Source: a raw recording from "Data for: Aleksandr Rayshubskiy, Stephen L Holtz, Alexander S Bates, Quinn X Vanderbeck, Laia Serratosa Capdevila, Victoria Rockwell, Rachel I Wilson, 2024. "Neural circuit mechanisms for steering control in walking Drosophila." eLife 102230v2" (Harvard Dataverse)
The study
The authors examine how neural circuits control steering in walking Drosophila. This part of the deposit is volumetric two-photon imaging of the central complex: 177 trials of 60.5 s from four experimental and four control flies.

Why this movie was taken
It is one routine trial (experimental fly 23, trial 2), not chosen for what it shows, so it may be uneventful. The fly is inferred to be tethered on a ball. From file labels, GCaMP6f (brighter when calcium rises) is inferred in E-PG compass neurons and the ATP-gated channel P2X2 in P-EN1 neurons; controls lack the P-EN1 driver. Pulses on an unlabelled rig channel, inferred to be pump puffs (presumably ATP; dose and site unrecorded), fall at 14.1, 37.3 and 53.2 s. Top: green, inferred GCaMP6f; magenta, red detector, source unknown. Bottom: green dF/F of the same field, black-red-yellow-white for 0 to 1.4, relative to each pixel's 20th percentile. 250 frames, 0.2421 s apart, 0 to 60.5 s. Each frame averages 3 volumes of 16 planes, so depths overlap. Smoothed, no motion correction: brain movement can also change dF/F. Neuropil, orientation and pixel size are not given; walking is not shown.

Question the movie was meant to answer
Does calcium signal in the imaged neurons change over the trial, where, and with what relation, if any, to the puffs?

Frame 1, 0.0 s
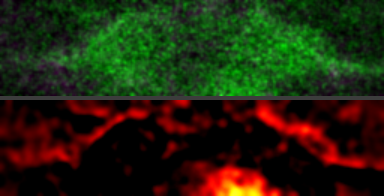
The cells in view are inferred to be E-PG compass neurons, which in other work hold a local "bump" of calcium around the ellipsoid body that tracks the fly's heading, with a matching copy in the protocerebral bridge. Recurrent excitation and broad inhibition keep the bump compact, and P-EN neurons, driven by turning, push it around the ring. P-EN1 cells here presumably carry P2X2, so an ATP puff should depolarise them and, through their synapses, shift E-PG activity without a real turn. The test is whether E-PG calcium jumps or relocates after 14.1, 37.3 and 53.2 s.

No puff has come yet, so the present activity is ongoing. GCaMP6f fills two broad lobes flanking a dimmer midline, yet most of that neuropil sits near its own baseline, so its brightness mainly reflects indicator content and resting calcium. One compact patch beside the midline, cut off by the field's lower edge, is well above baseline, and is probably part of a heading bump, though the neuropil is not identified. The thin bands tracing the outer margins of both lobes more likely reflect a slight brain displacement than firing, since they follow tissue edges.

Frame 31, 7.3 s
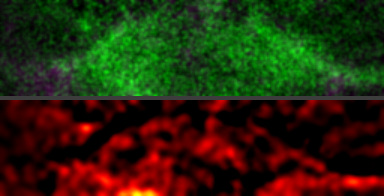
No puff has arrived, so these changes are spontaneous. The patch beside the midline stays raised, unevenly, until about 1.5 s and is gone by 2.4 s, a decline compatible with GCaMP6f decay after its neurons fall quiet. The adjoining lobe then holds a weak, patchy rise, clearest near 1.2 and 4.9 s, with little else above baseline. At 7.3 s a new compact patch appears at the base of the opposite lobe, also cut off by the field edge.

If these are E-PG arbors, a turn could have moved the heading bump, but no patch is seen travelling between the two sites and walking is not shown.

Brain movement competes with that reading. The upper lobe margins were raised at 0 and 1.2 s and again at 6.8 s; by 7.3 s they are dark and the lateral process has shifted toward the lower edge, so the tissue slid abruptly the other way. Allowing for these slides removes only part of either patch: the first keeps most of its height, and the second survives more weakly. Both are therefore more likely calcium than displacement, although the cut-off edge still hides their full extent.

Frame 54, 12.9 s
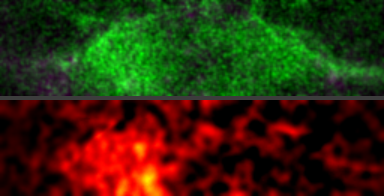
The neurons innervating one lobe raise their calcium before any puff, after several seconds of activity at the midline. The patch at this lobe's base outlasts the displacement of 7.3 s: it is just as bright at 7.5 s, when the tissue has mostly slid back, so it was largely calcium. GCaMP6f then shifts along the lower edge to the midline base by about 8 s and stays weakly raised there until about 11 s. By 11.2 s the lobe's base is active again, the midline darkens by 11.9 s, and after a dip at 12.1 s most of the lobe fills by 12.9 s, strongest toward its base and inner side, while the opposite lobe stays near baseline. The rise runs through the lobe's interior with almost no sideways displacement, which favours calcium, although a depth shift affecting one side is not excluded.

If these are E-PG arbors, a bump may have drifted from this lobe to the midline and back, as P-EN input would move it during turns. Recurrent excitation may then be strengthening it here while inhibition keeps the other side quiet. Turning and walking speed are not shown.

Since both the midline activity and this rise precede the 14.1 s puff, similar activity afterwards cannot simply be credited to P2X2.

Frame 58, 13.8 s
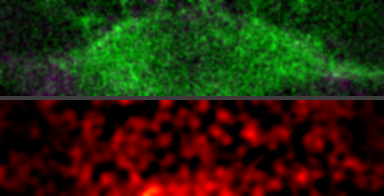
The neurons innervating the active lobe lose most of their calcium before the puff at 14.1 s, so this episode both began and ended spontaneously. GCaMP6f falls unevenly: it is already weaker at 13.1 s, still raised across the lobe's lower half at 13.4 s, and close to baseline through most of the lobe by 13.8 s. A fall over about a second fits firing that stops, followed by calcium clearance and indicator decay. The lobe outlines stay nearly in place, which favours calcium over sideways sliding, although a depth shift could still contribute.

What remains is a band along the lower field edge, from the lobe's inner base across the midline; weaker activity had appeared beyond the midline by 13.4 s. If these are E-PG arbors, the bump may be moving medially or out of view, but the cut-off edge leaves this uncertain.

The lobe therefore approaches the puff nearly quiet, which eases the earlier worry about persisting activity there, but not at the midline.

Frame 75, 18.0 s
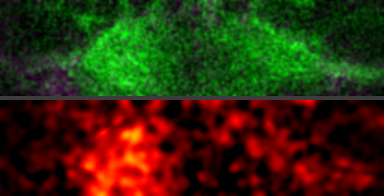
The neurons at the midline base raise their calcium strongly within about half a second of the 14.1 s puff, making this the first candidate puff response. GCaMP6f there is far above baseline at 14.6 s, with a shoulder toward the previously active lobe; by 15.3 s it centres just beyond the midline, then fades through 17.3 s. If ATP excited P-EN1 cells, their synapses could have pulled an E-PG bump here. But a weak band already lay along this edge at 13.8 s, so the puff may only have amplified or coincided with a spontaneous shift.

Brain displacement is a poor explanation for the whole rise: paired margin bands peak near 16.5 s, when the patch is already waning, though movement may have altered its size.

By 18.0 s the patch is gone and the previously active lobe brightens through its interior again, without those bands. The bump has perhaps returned, but no path between the sites is visible, and nearly 4 s after the puff a direct effect is uncertain.

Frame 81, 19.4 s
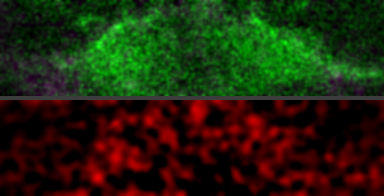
The neurons innervating the active lobe fall quiet again, about 5 s after the puff. GCaMP6f declines through the lobe's interior from 18.0 s, is patchy by 18.7 s and is near baseline by 19.4 s. The fall takes about a second, much like the pre-puff one, which suggests firing drops early and clearance plus indicator decay shape the rest. The lobe outline barely shifts, so sideways displacement is not the main cause, though a depth change is still possible.

This time the lower midline stays dark, so no handover to that site is visible. Instead the opposite lobe's interior rises weakly, to about 20% above baseline at 19.0 s, with faint signal arching through the upper tissue between the lobes, and is quiet again after 19.4 s. The tissue moves too little to produce this. If these are E-PG arbors, a weak bump may have passed over the upper side of the ring, but the signal is faint and brief, so separate weak activity is equally possible.

Because the same lobe rose and fell similarly before the puff, this second episode needs no P2X2 drive to explain it.

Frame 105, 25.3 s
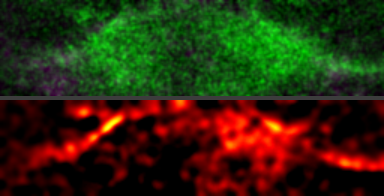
The imaged neurons appear to hand activity from one lobe across the midline to the other, and then up into that lobe's interior. GCaMP6f fills one lobe at 20.2 s, is strongest at its base at 20.4 s, weakens and stretches along the lower edge toward the midline by 21.4 s, is modest there at 22.4 s, then reaches the inner base of the other lobe (the one with the clearer lateral process) at 23.3 s. That lobe's interior stays weakly raised at 24.3 s and strengthens by 25.3 s.

If these are E-PG arbors, this fits a heading bump pushed along by P-EN input during a turn, though the cut-off edge and weak midline stage leave two separate episodes possible.

Paired margin bands at 25.3 s signal displacement, but the interior had already brightened by 24.5 s, before the tissue moved, so this one-sided rise is mostly calcium.

No puff falls here, so reaching the midline does not require one. The midline signal is only about a third as high as after the 14.1 s puff, however, and it builds over more than a second, so the puffed rise still stands out in size and speed.

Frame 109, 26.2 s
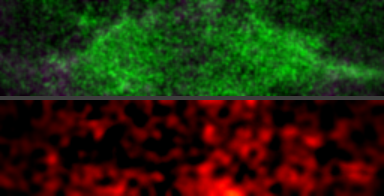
The neurons innervating the lobe with the lateral process lose most of their raised calcium within about a second, with no puff near. GCaMP6f is still up through this lobe's interior at 25.5 and 25.8 s, while the paired margin bands are already shrinking. By 26.0 s it is weaker, and by 26.2 s it is scattered and close to flicker. An interior signal on one side that briefly outlasts the bands supports a real calcium component in the 25.3 s rise. The fall again fits firing that stops, followed by clearance and indicator decay.

At 26.2 s a patch brightens at this lobe's inner base, beside the midline. If these are E-PG arbors, a weakened bump may be shifting medially. The tissue has by now returned almost to its usual position, so sliding explains little of the patch, but it is weak and seen in only one frame so far.

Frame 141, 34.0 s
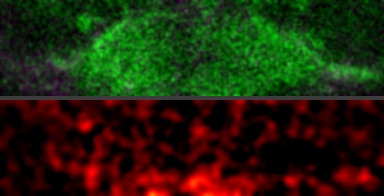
The imaged neurons keep the lobe with the lateral process weakly active for several seconds, fall quiet, and then switch on the opposite lobe, all without a puff. GCaMP6f is diffusely raised through the lateral-process lobe at 27.5 and 28.9 s, so the loss at 26.2 s was only a dip. The patch at its inner base fades by 28 s and returns from 28.4 to 29.1 s. By 30.1 s the base is dark and the signal lies toward this lobe's upper inner edge. Margin bands show some sliding then, but the raised interior remains once that is allowed for, so weak activity probably moved up the lobe. It fades by 31.5 s, and little remains at 32.8 s.

At 33.3 s the opposite lobe brightens abruptly, from its base up into the interior, then weakens over half a second as the signal spreads along the lower edge; by 34.0 s the midline base leads. If these are E-PG arbors, a bump has re-formed in that lobe and shifted toward the midline, the same order as at 20.2–22.4 s. The tissue hardly moves, so calcium dominates. This midline signal precedes the 37.3 s puff, so it must count as baseline.

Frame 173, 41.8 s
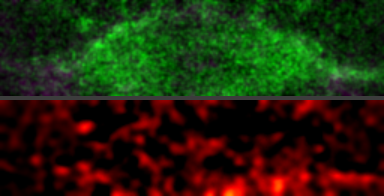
The neurons at the midline base raise their calcium strongly around the 37.3 s puff, repeating the response after the first puff. Just before, at 36.7 s, GCaMP6f is weakly raised both in the lobe opposite the lateral process and at the midline base itself. It climbs within half a second of the puff, and by 37.9 s a far brighter patch sits at the midline base, with a shoulder toward that lobe, as at 14.6 s. It peaks near 38.4 s, is still strong at 39.1 s, lies nearer the lateral-process lobe by 40.6 s, and leaves weak patches there at 41.8 s. Three seconds outlasts simple indicator decay, so firing probably continued.

The repetition restores some weight to a puff effect, because the rise is three to four times the activity already present there and much faster than the unpuffed crossing. If these are E-PG arbors, ATP-driven P-EN1 cells may have pulled the bump to the midline, after which the ring or a turn carried it on.

The puff may also have nudged the brain: paired margin bands appear at 37.9 s. But the patch is brightest after the tissue has returned, and it also brightens the raw signal, so calcium dominates. A boosted spontaneous shift and a sensory response to the puff remain alternatives.

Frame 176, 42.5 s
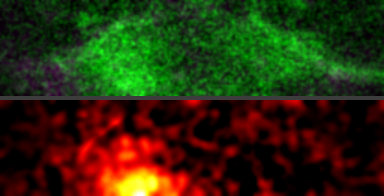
The neurons innervating the lobe opposite the lateral process switch on abruptly, about 5 s after the 37.3 s puff. The weak activity at the lateral-process lobe's inner base fades from 41.8 to 42.3 s while a faint rise appears at this lobe's base. By 42.5 s, GCaMP6f there nears the top of the scale, spreading up the interior. So steep a rise within one frame suggests many neurons firing together, with the indicator following quickly.

If these are E-PG arbors, the activity may have jumped across rather than crept along: both bases are weakly active at 42.0 s, and recurrent excitation plus inhibition could then let one site win. Activity passing below the field is also possible.

The raw signal brightens too, and the faint margin band on this side is far too weak to explain the rise, so calcium dominates. The same lobe's base rose about 6 s after the first puff, but two delayed events in a spontaneously active lobe are weak evidence for P2X2 drive.

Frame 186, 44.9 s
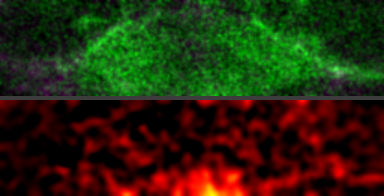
The imaged neurons drive the lobe opposite the lateral process to a peak, then pass activity toward the midline base, with no new puff. GCaMP6f fills most of this lobe's interior at the top of the scale by 43.0 s, is still strong at 43.2 s, and falls over the next second. As it fades, the signal stretches along the lower edge: the lobe's base and midline are both raised at 44.2 and 44.5 s, and by 44.9 s the midline leads.

If these are E-PG arbors, P-EN input may be pushing the bump medially during a turn. The overlap could also be old calcium clearing while new neurons fire, so a short jump remains possible.

The lateral process stays raised from 43.0 s, suggesting slight sliding, but its steadiness cannot explain the changing peak location. This repeats the route begun at 20.4 s, so midline activity clearly does not require a puff; timing and strength remain the better evidence for one.

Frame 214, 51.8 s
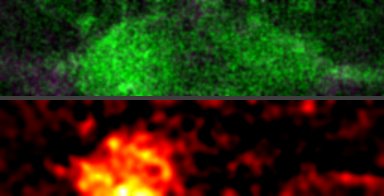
The imaged neurons carry activity across the midline into the lateral-process lobe and later re-form it in the opposite lobe, ending in a strong burst there, all before the 53.2 s puff. GCaMP6f peaks at the midline and the lateral-process lobe's inner base at 45.2–45.7 s, the strongest unpuffed signal at that site so far. It still leads at that inner base at 46.2 s, spreads weakly into the interior by 47.1 s and remains there at 48.4 s, then fades. At 49.3 s the opposite lobe's base switches on within one frame, and the midline follows. Both are raised at 49.6 s, the midline leads at 50.5 s, and by 51.8 s that opposite lobe is filled.

If these are E-PG arbors, the outward leg fits a bump pushed along by P-EN input as the fly turns. The return looks less like a slide: the opposite lobe starts before the midline does, so the bump may have re-formed there, wandered to the midline and come back, or moved below the field.

Displacement bands at 46.2 and 47.1 s distort the outward leg only slightly. The final burst also brightens the raw signal without a matching margin band, so calcium dominates.

A burst this strong without a recent puff further weakens a P2X2 origin for the 42.5 s event, and leaves the next puff with an active lobe as its baseline.

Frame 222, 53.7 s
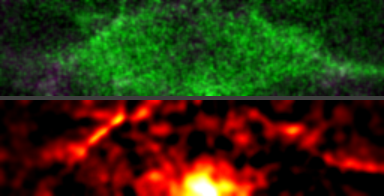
The imaged neurons shift from the lobe opposite the lateral process to the midline base around the 53.2 s puff, the third puff paired with midline activity. The lobe's GCaMP6f peaks at 52.2–52.5 s and is already falling before the puff: by 53.0 s it has lost about a third of its signal, though it is still strong and the midline is nearly dark. At 53.2 s the lobe is down to less than half its peak. By 53.5 s the midline is rising, and by 53.7 s it is near the top of the scale, a climb of half a second, where the unpuffed rise before 45.2 s took nearly two.

If these are E-PG arbors, ATP-excited P-EN1 cells may have driven a new site, with ring inhibition helping to silence the old one. But inhibition from the new site cannot explain a decline that began first: the bump may already have been leaving this lobe, as before the first puff, and the puff may have captured it. Both sites are weak together at 53.5 s, compatible with a jump or a fast slide.

The nearly dark midline beforehand makes this the strongest case yet for a puff effect, because continuing local activity cannot explain it. Paired margin bands at 53.7 s mark real displacement, but the rise began before them, survives once it is allowed for and brightens the raw signal. A spontaneous turn or a sensory response to the puff remains possible.

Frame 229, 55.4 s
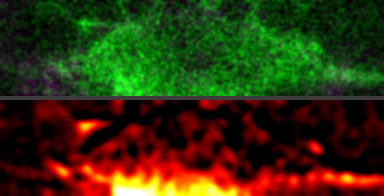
The neurons at the midline base hold their calcium high for about a second, then activity returns toward the lobe opposite the lateral process, about 2 s after the puff. GCaMP6f at the midline is strongest from 53.9 to 54.4 s, still strong at 54.9 s and weaker by 55.2 s. It stays high at 54.4 s although the margin bands dim, and the raw signal brightens too, so calcium dominates the response. The plateau suggests continued firing, perhaps from lingering ATP drive onto P-EN1 cells or from recurrent excitation.

At 55.2 s the signal spreads weakly along the lower edge, and by 55.4 s that lobe's base leads while the midline remains raised. If these are E-PG arbors, the bump may be relaxing back once the drive wanes, or a turn may be moving it. After the second puff activity went to the other side, so no fixed direction follows.

The last step is partly suspect: margin bands vanish and the lateral process brightens, as when tissue slid toward the lower edge. The raw brightening at the lobe's base still favours some real calcium.

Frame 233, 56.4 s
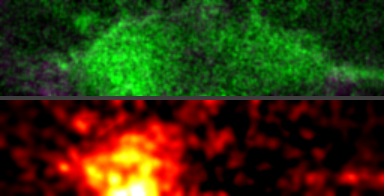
The imaged neurons complete the transfer from the midline to the lobe opposite the lateral process, about 3 s after the 53.2 s puff. Midline GCaMP6f falls in steps, still about half-scale at 55.6 s and about a third at 55.9 and 56.1 s, and reaches baseline only by 56.4 s, while the lobe's base stays near the top of the scale. Activity meanwhile climbs into the interior, dips slightly at 56.1 s and reaches highest at 56.4 s.

The lateral process fades over this second as the lobe's signal spreads, so the sliding that made the 55.4 s step suspect is easing and calcium must account for most of the rise, which also brightens the raw signal.

If these are E-PG arbors, the bump has probably re-formed where it sat before the puff. The overlap between the two sites for about a second looks more like a slide along the lower edge than a sudden silencing, although slow indicator decay at the midline would blur a jump in the same way. That would fit P-EN1 drive wearing off, as an earlier heading estimate or visual input reasserts itself. A turn could do the same, and this lobe also fires strongly without puffs, so the return alone does not demonstrate recovery from P2X2 drive.

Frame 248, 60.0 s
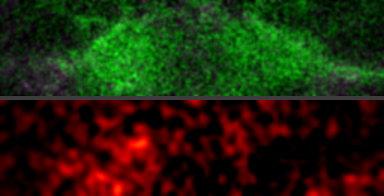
The neurons innervating the lobe opposite the lateral process fire to a still higher peak, then fall quiet in place. GCaMP6f fills the lobe at 56.6–56.9 s, so 56.4 s was not the maximum. It remains strong at 57.6 s, drops to a moderate level by 58.3 s and lingers, with a partial rebound at the base at 59.3 s, before nearing baseline at 60.0 s. This tail is too long for indicator decay alone, so weaker firing probably continued.

Dark outer margins and a bright lateral process at 58.3 s indicate sliding toward the lower edge, which may distort that step, but the raw signal dims too.

The midline shows only a brief, weak rise near 59 s and no lasting handover. If these are E-PG arbors, the bump has probably weakened, perhaps as the fly slowed, or left the field.

Across the trial, the three highest midline peaks each follow a puff within about 1.2 s and are about twice the largest unpuffed one. That fits P-EN1 drive, but unpuffed crossings and the lack of walking data leave causation open.

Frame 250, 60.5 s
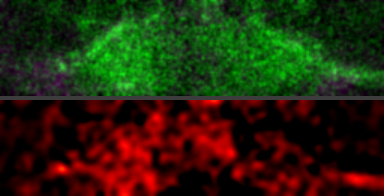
The imaged neurons end the trial largely quiet, with no new bump forming. GCaMP6f stays weakly and patchily raised in the lobe opposite the lateral process, so its activity has tapered off rather than stopped cleanly. The midline base, where signal rose around each puff, remains near baseline 7 s after the last one, so no lasting change is visible there.

At 60.5 s a weak rise appears in the upper tissue between the lobes, ending sharply at the inner side of the lateral-process lobe. It is present in only one frame, barely above flicker, and the lateral process brightens too, as in earlier sliding toward the lower edge. Tissue displacement is therefore at least as likely as firing.

If these are E-PG arbors, the bump is probably weak or outside the field. In other work, E-PG bump amplitude varies with turning speed [PMC5440168], so a fly turning little could show a weak bump, but walking is not shown here.

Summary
E-PG compass neurons (inferred here), in other work, hold a calcium bump that tracks heading. Recurrent excitation and inhibition keep it compact, and P-EN input moves it as the fly turns [PMC5440168]. P2X2 in P-EN1 cells should let ATP move it without a turn.

In this movie, activity usually occupied one main site at a time: either lobe's base or interior, or the midline base. Midline calcium climbed within about half a second of each puff, to peaks at 14.8, 38.4 and 53.9 s. Without a puff, the lobe opposite the lateral process repeatedly lit first and activity then shifted along the lower edge toward the midline (7.3–8, 20.2–22, 33.3–34 and 42.8–45.5 s), twice continuing into the other lobe (23–25 and 46–48 s). It was weak near 32.8 s and again from 60.0 s. Tissue displacement repeatedly added margin bands, but the main lobe and midline rises survive once it is allowed for.

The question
Largely answered for timing, not for cause. GCaMP6f signal clearly changes, in both lobes and at the midline base. The three highest midline peaks of the trial each follow a puff, at about twice the largest unpuffed peak (45–46 s). Shifting the three puff times together around the trial matched the average rise in only about 1% of cases. The third puff is clearest for the midline, which was nearly dark at 53.0 s and near the top of the scale at 53.7 s, although the lobe had begun to fade about 0.7 s before the puff. Weak midline activity preceded the first two puffs.

Other trials strengthen the link. In fly 19 (trial 27) and fly 17 (trial 6), both with the P-EN1 driver, all ten puffs were followed within about half a second by a strong rise at the same midline base. Of two control trials, one (fly 03) showed no clear puff-linked rise. The other (fly 04) showed slower, variable rises inside the lateral-process lobe, strongest after one puff, so a sensory or walking response to puffs is possible. The comparison favours P-EN1 drive, but puff site, dose and walking are unrecorded and few trials were compared.

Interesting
1. A common landing site. Here and in the two other flies with the P-EN1 driver, activity reached the midline base from different starting sites, so the puff seems to impose a position rather than a fixed-size shift. The tissue in those flies looks like a ring with a dark centre, which fits the ellipsoid body. High confidence in the pattern, low in the mechanism; the pipette may simply reach the same P-EN1 arbors each time. Move the pipette and vary the pre-puff bump position.

2. Capture or jump. From 53.0 to 53.7 s the lobe dimmed as the midline rose, both weak at 53.5 s. Because the lobe began to fade before the puff, inhibition from the new site cannot be the whole cause; the puff may have captured a bump already leaving. Low to moderate confidence. Image the whole neuropil faster, trigger puffs while the bump is steady, and block inhibition.

3. A favoured lobe and route. The lobe opposite the lateral process fired strongly with and without recent puffs (42.5–43.2, 51.8 and 56.6–56.9 s), and most unpuffed crossings began there. This could reflect repeated turns in one direction, a preferred heading, or unequal depth or expression. Confident in the bias here, unsure why. Record walking, rotate a visual cue and compare trials and flies.

